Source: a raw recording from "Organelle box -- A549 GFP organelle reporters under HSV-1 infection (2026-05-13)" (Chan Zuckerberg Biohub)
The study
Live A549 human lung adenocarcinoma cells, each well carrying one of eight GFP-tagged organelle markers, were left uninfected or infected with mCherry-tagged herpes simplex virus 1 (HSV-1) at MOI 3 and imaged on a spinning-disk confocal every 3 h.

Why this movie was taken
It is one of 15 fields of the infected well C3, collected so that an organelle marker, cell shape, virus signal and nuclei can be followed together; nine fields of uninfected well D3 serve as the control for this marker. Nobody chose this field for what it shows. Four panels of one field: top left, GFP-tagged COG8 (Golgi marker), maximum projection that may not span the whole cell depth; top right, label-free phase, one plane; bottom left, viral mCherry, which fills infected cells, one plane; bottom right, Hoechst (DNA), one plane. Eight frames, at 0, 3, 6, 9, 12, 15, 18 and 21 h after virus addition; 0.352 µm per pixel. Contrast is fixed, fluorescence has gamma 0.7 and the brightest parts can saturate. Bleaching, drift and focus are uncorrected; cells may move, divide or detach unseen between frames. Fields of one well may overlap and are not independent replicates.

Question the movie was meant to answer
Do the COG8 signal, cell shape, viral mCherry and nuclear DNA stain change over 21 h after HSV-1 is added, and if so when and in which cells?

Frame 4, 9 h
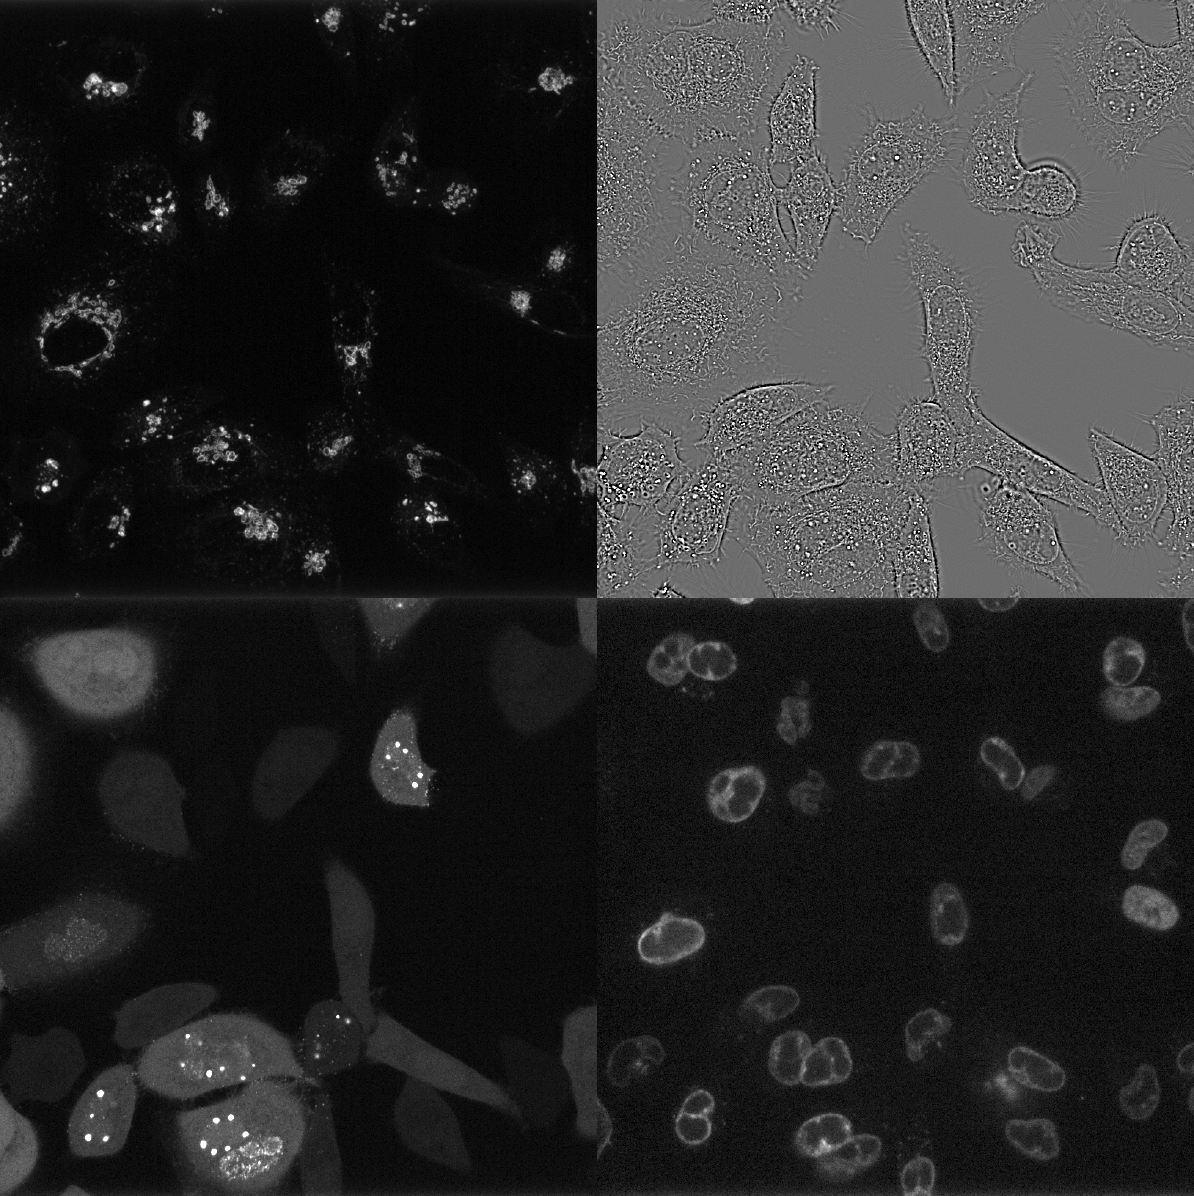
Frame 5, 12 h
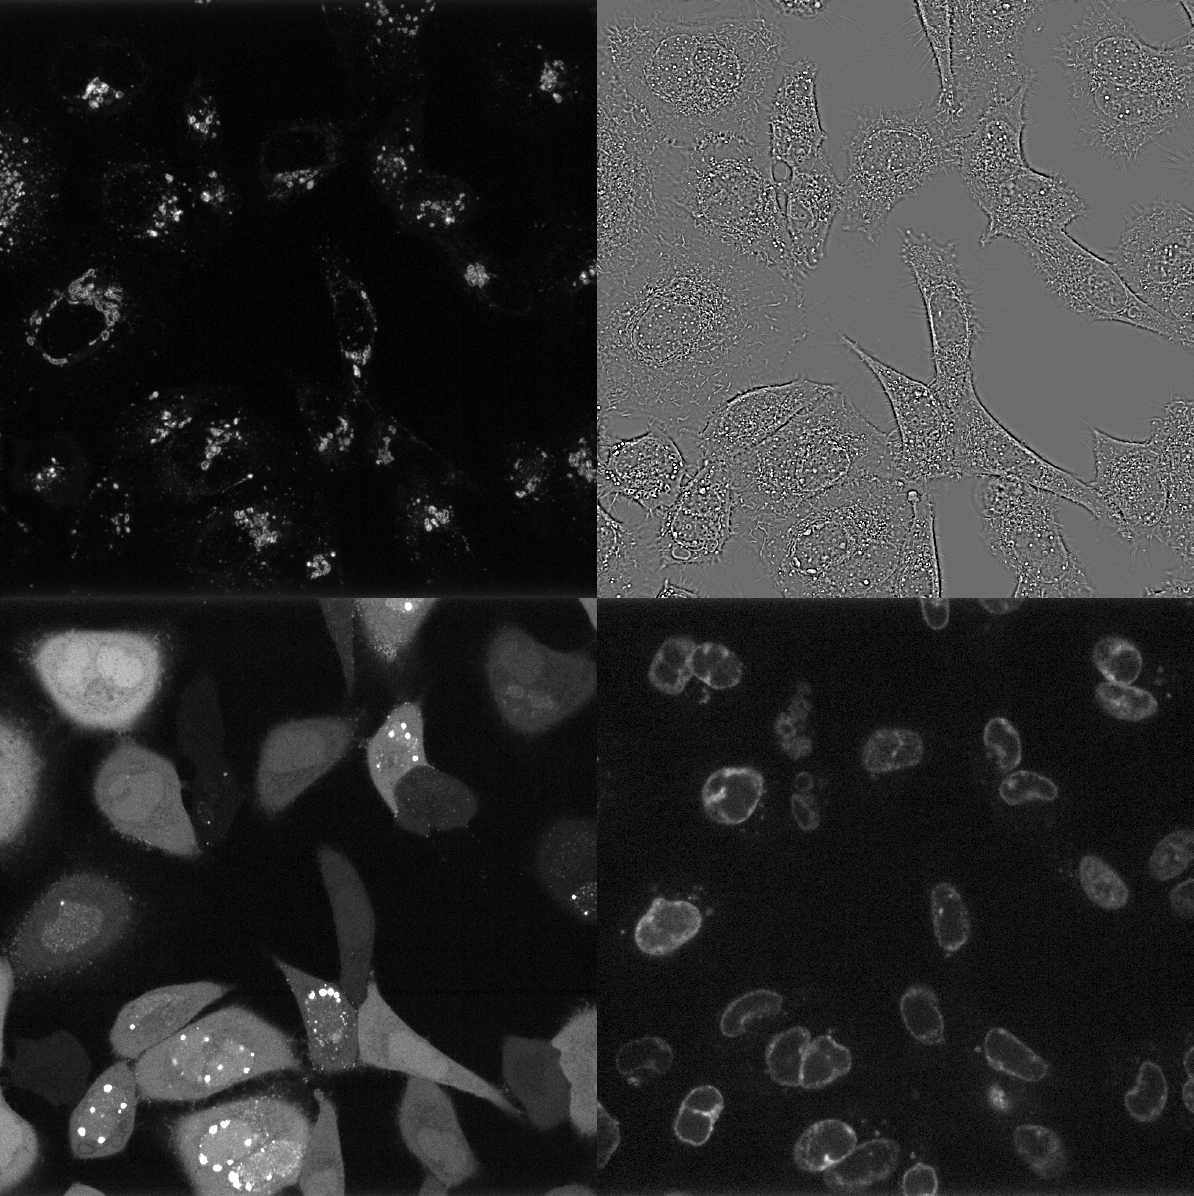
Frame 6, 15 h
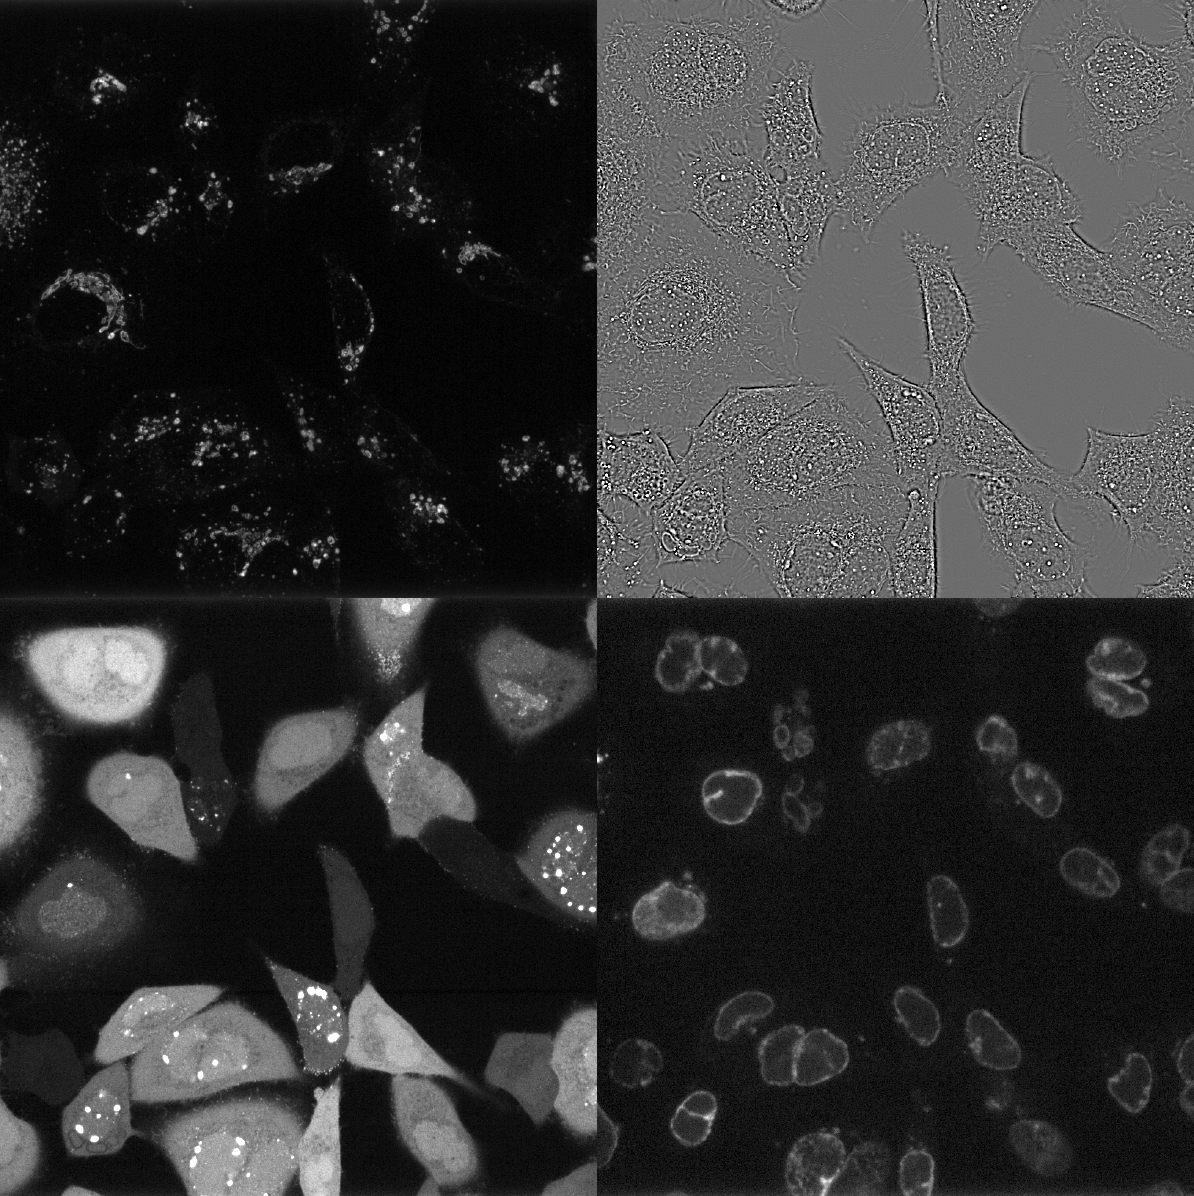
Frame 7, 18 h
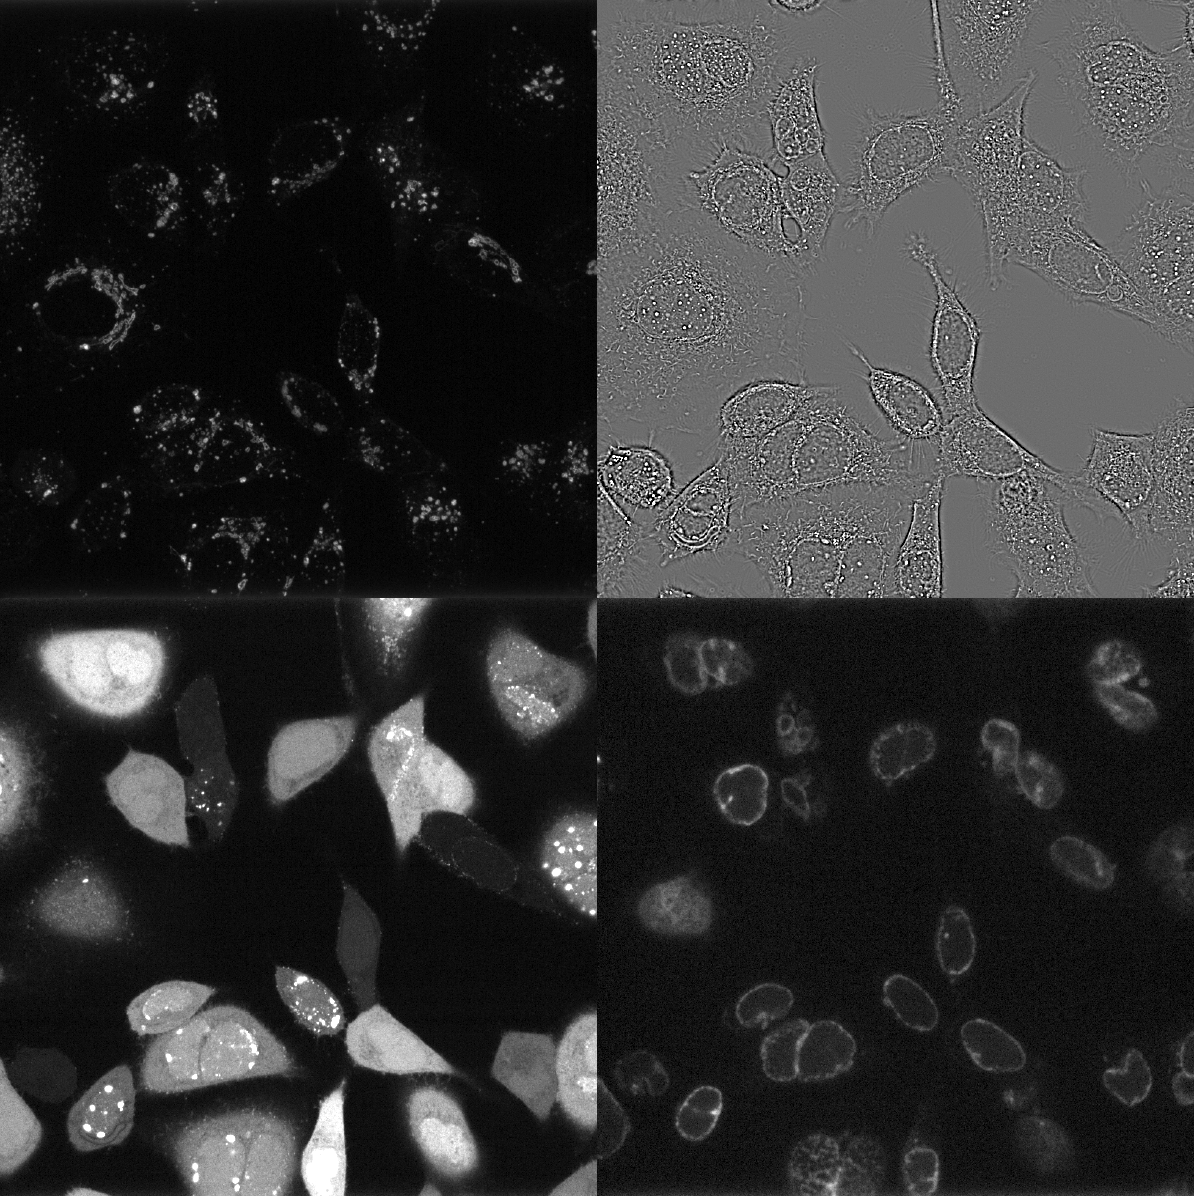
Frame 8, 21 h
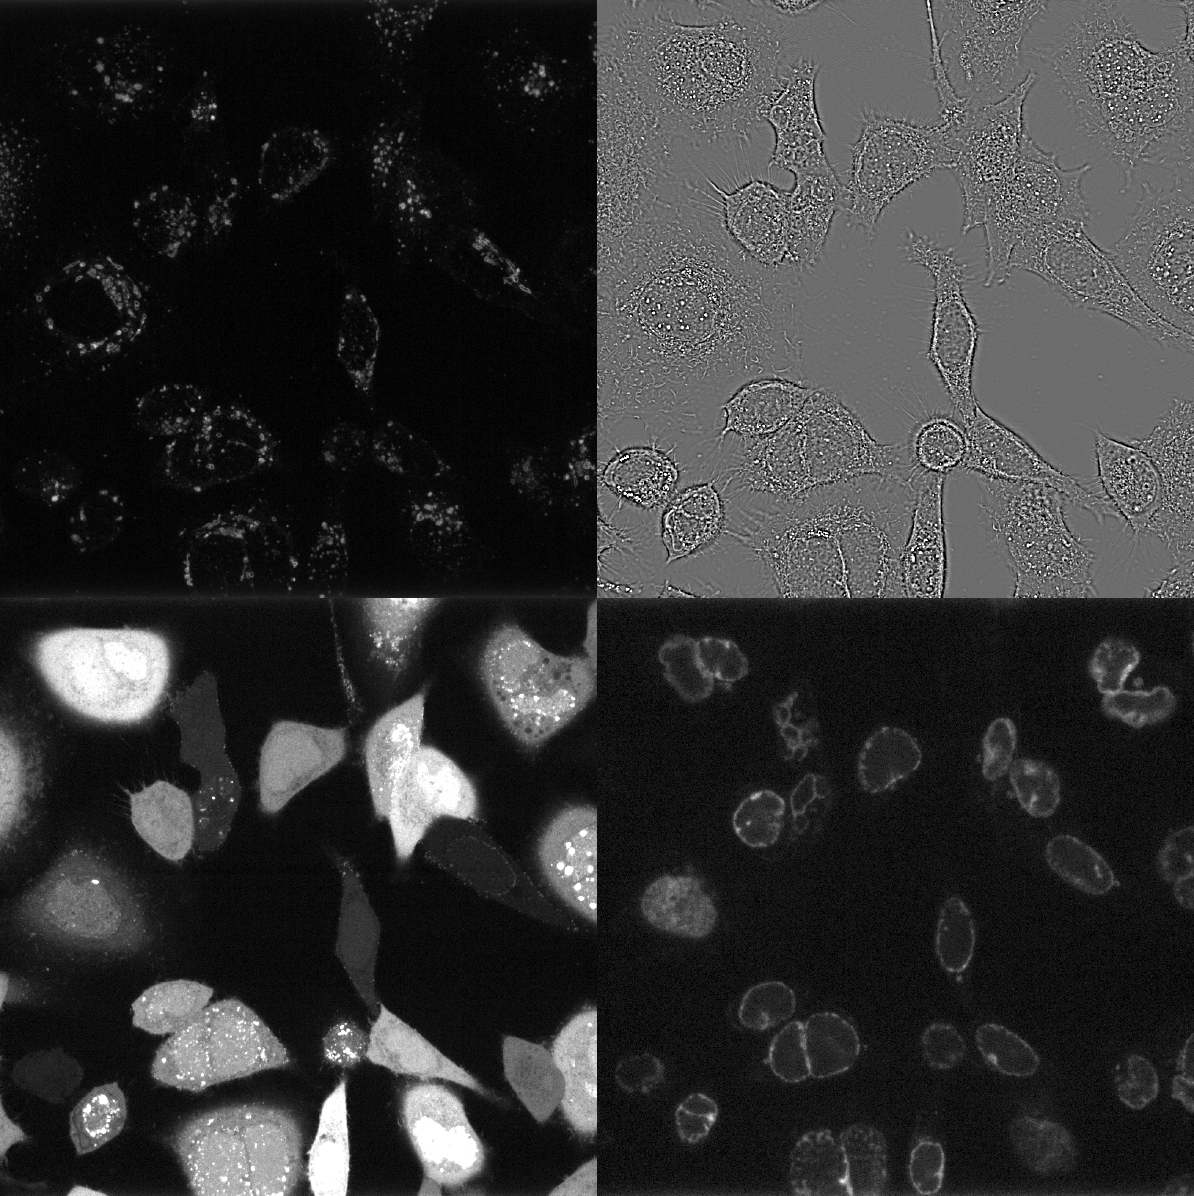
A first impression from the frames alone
Infected cells split into a diffuse-fill type and a nuclear-focus type, and the two rarely interconvert. Seen: some cells fill brightly with mCherry and never show prominent large nuclear foci, while others put much of their visible signal into large foci over a weak fill; the large lower binucleate cell has both. The type seems set by about 12 h and mostly lasts to 21 h, so it does not look like a simple early-to-late series. The background describes mCherry only as filling infected cells, so the foci are unexplained. Known: capsid proteins carrying a fluorescent tag can form nuclear assembly foci, whereas free fluorescent protein stays diffuse. Inference: the causes could be two reporter forms (intact and cleaved fusion), mixed viral genotypes, or a real fork in assembly efficiency between host cells.

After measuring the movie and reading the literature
Infected cells mostly keep spotted or even signal
Among lung cells infected with the same red-tagged herpes virus, some gather the red signal into bright spots in the nucleus and others stay evenly filled; 35 of 57 nuclei that could be followed kept their pattern, but intermediates and a few switches exist, and the cause was not tested.

The first reader saw two kinds of infected cell: evenly red, or with bright nuclear spots. Both patterns are seen, from 9 to 21 h in this field and three more of the same well; an uninfected field is almost dark. With display gamma undone and clipped nuclei dropped, 30-43% of nuclei had strong focus contrast and about half had little.

Two clean types were not shown. A two-group model beats a skewed single peak at 12 h, loses at 15 and 18 h, and depends on the brightness cut at 9 and 21 h; 6-19% of nuclei are intermediate. Nor are focal cells weakly filled: their even signal is equal or higher.

The claim I keep is persistence, in the nuclei that could be followed: 35 of 57 tracks stayed in one outer class, 15 involved the middle class without crossing, and 7 crossed, of which 3 are clear diffuse-to-focus changes, 2 artefacts and 2 unclear. Against this, 22 of 36 high and 16 of 39 low nuclei at 12 h were lost by 21 h and 12 more became too bright to score. Persistence to 21 h thus rests on 25 scored nuclei from these two classes, and 'rarely interconvert' is not secure.

Time since signal onset does not explain the pattern (rho -0.11), nor does reporter amount. Chromatin is pushed to the nuclear edge equally in both, an indirect sign that diffuse cells are not simply blocked early. Nuclei sharing a cell mostly agree (28 of 35 pair-frames, one opposite), so the difference looks more like a property of the cell, or of the virus that entered it, than of each nucleus.

The cause is untested. My account, by inference, is cell-to-cell variation in aggregation or assembly of a tagged capsid-type protein; a mixed stock, or fusion plus free mCherry, is almost as likely. The record does not name the construct.

Could the data handling create it? A single mCherry plane can miss foci, gamma display and clipping hide them in bright nuclei, and 3-h gaps break tracks. These can bias fractions and inflate persistence, but not make foci in unsaturated cells. The GFP projection is not used.

Nearest paper: PMC3432071, where tagged VP26 aggregates in a time-, tag- and cell-type-dependent fraction of fixed nuclei. HSV-1 single-cell variability is also known. Left as new is following live nuclei, a modest extension and possibly a tag effect. Decisive tests: name the construct, plaque-purify, take red z-stacks, stain VP5 and ICP8.

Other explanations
(a) Mixed stock, or fusion and free mCherry as two reporter forms, about 0.38. For: bright diffuse cells without foci through their scored frames; same rim/core Hoechst in both classes (p=0.08-0.96); co-resident nuclei agree in 28 of 35 pair-frames. Against: late diffuse-to-focus conversions, though delayed fusion expression could give these. Test needed, not runnable here: identify construct, plaque-purify.
(b) One time series seen at different onsets, about 0.12. For: 3 clear conversions; few large foci giving way to many small puncta at 21 h in the lower binucleate cells. Against: contrast does not rise with time since onset (rho -0.11, p=0.13; strong foci in 32, 35, 32, 29, 55% at 0-4 frames after onset, n=68, 48, 38, 21, 11) nor depend on onset frame (rho -0.08). The last bin, n=11, is higher and leaves room for slow conversion.
(c) Diffuse cells blocked before viral DNA replication, about 0.05. Against: equal chromatin margination, only a proxy; no ICP8 stain.
(d) Focal plane, clipping or bleed-through as sole cause, about 0.05. A single plane can miss foci and clipping hides them late; but unsaturated nuclei at 9-12 h show both patterns, repeated over frames, and the uninfected field is dark.
(e) Bigger nuclei, weak: one focus measure gave rho 0.21 (p=0.048) at 12 h and 0.23 (p=0.034) at 18 h; the final measure gave none.

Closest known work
Nearest: PMC3432071 (opened in part), HSV-1 with GFP-, CFP- or mRFP-VP26. Same: nuclear aggregates in only a fraction of nuclei, scored none/single/grainy/aggregate over 4-12 h; for a GFP-VP26 double-tagged virus 25% of nuclei at 6 h and 70% at 10 h; depends on tag, cell line and time. Differs: fixed Vero cells, known construct, so single cells were not followed; mRFP tag aggregated least. Left as new: most followed live nuclei (35 of 57) keep their class.
PMC6570482 (opened by keyword): HSV-1 ICP4-YFP; diffuse nuclear, then replication-compartment, then cytoplasmic foci as temporal stages, diffuse also in aborted infection. Different protein, earlier stage.
PMC10374626 (opened by keyword): cell-to-cell variability not explained by cell cycle or size; no reporter foci in passages read.
PMC5977239 (opened by keyword): VP26-mNeonGreen HSV-2 without aggregation.
PMC12716837 (opened by keyword): eYFP-VP26 puncta, different question.
PMC2913958 (title and opening only): mutated VP26 aggregates in the nucleus.

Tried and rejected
First spot measure gave 0.00 in a cell with large foci; rejected. Blob-shape measure under-read clumped foci; kept only for the uninfected count. Local nuclear contrast agrees with the eye in labelled frames and was kept. Nuclear area, Hoechst texture, total Hoechst, nuclear/ring mCherry, rim/core Hoechst: none separates the classes consistently (total Hoechst p=0.033 at 15 h only). A nucleus-by-nucleus decision, proposed from two cells, was dropped after the pair count. Time since onset, tested in a check, did not explain contrast.

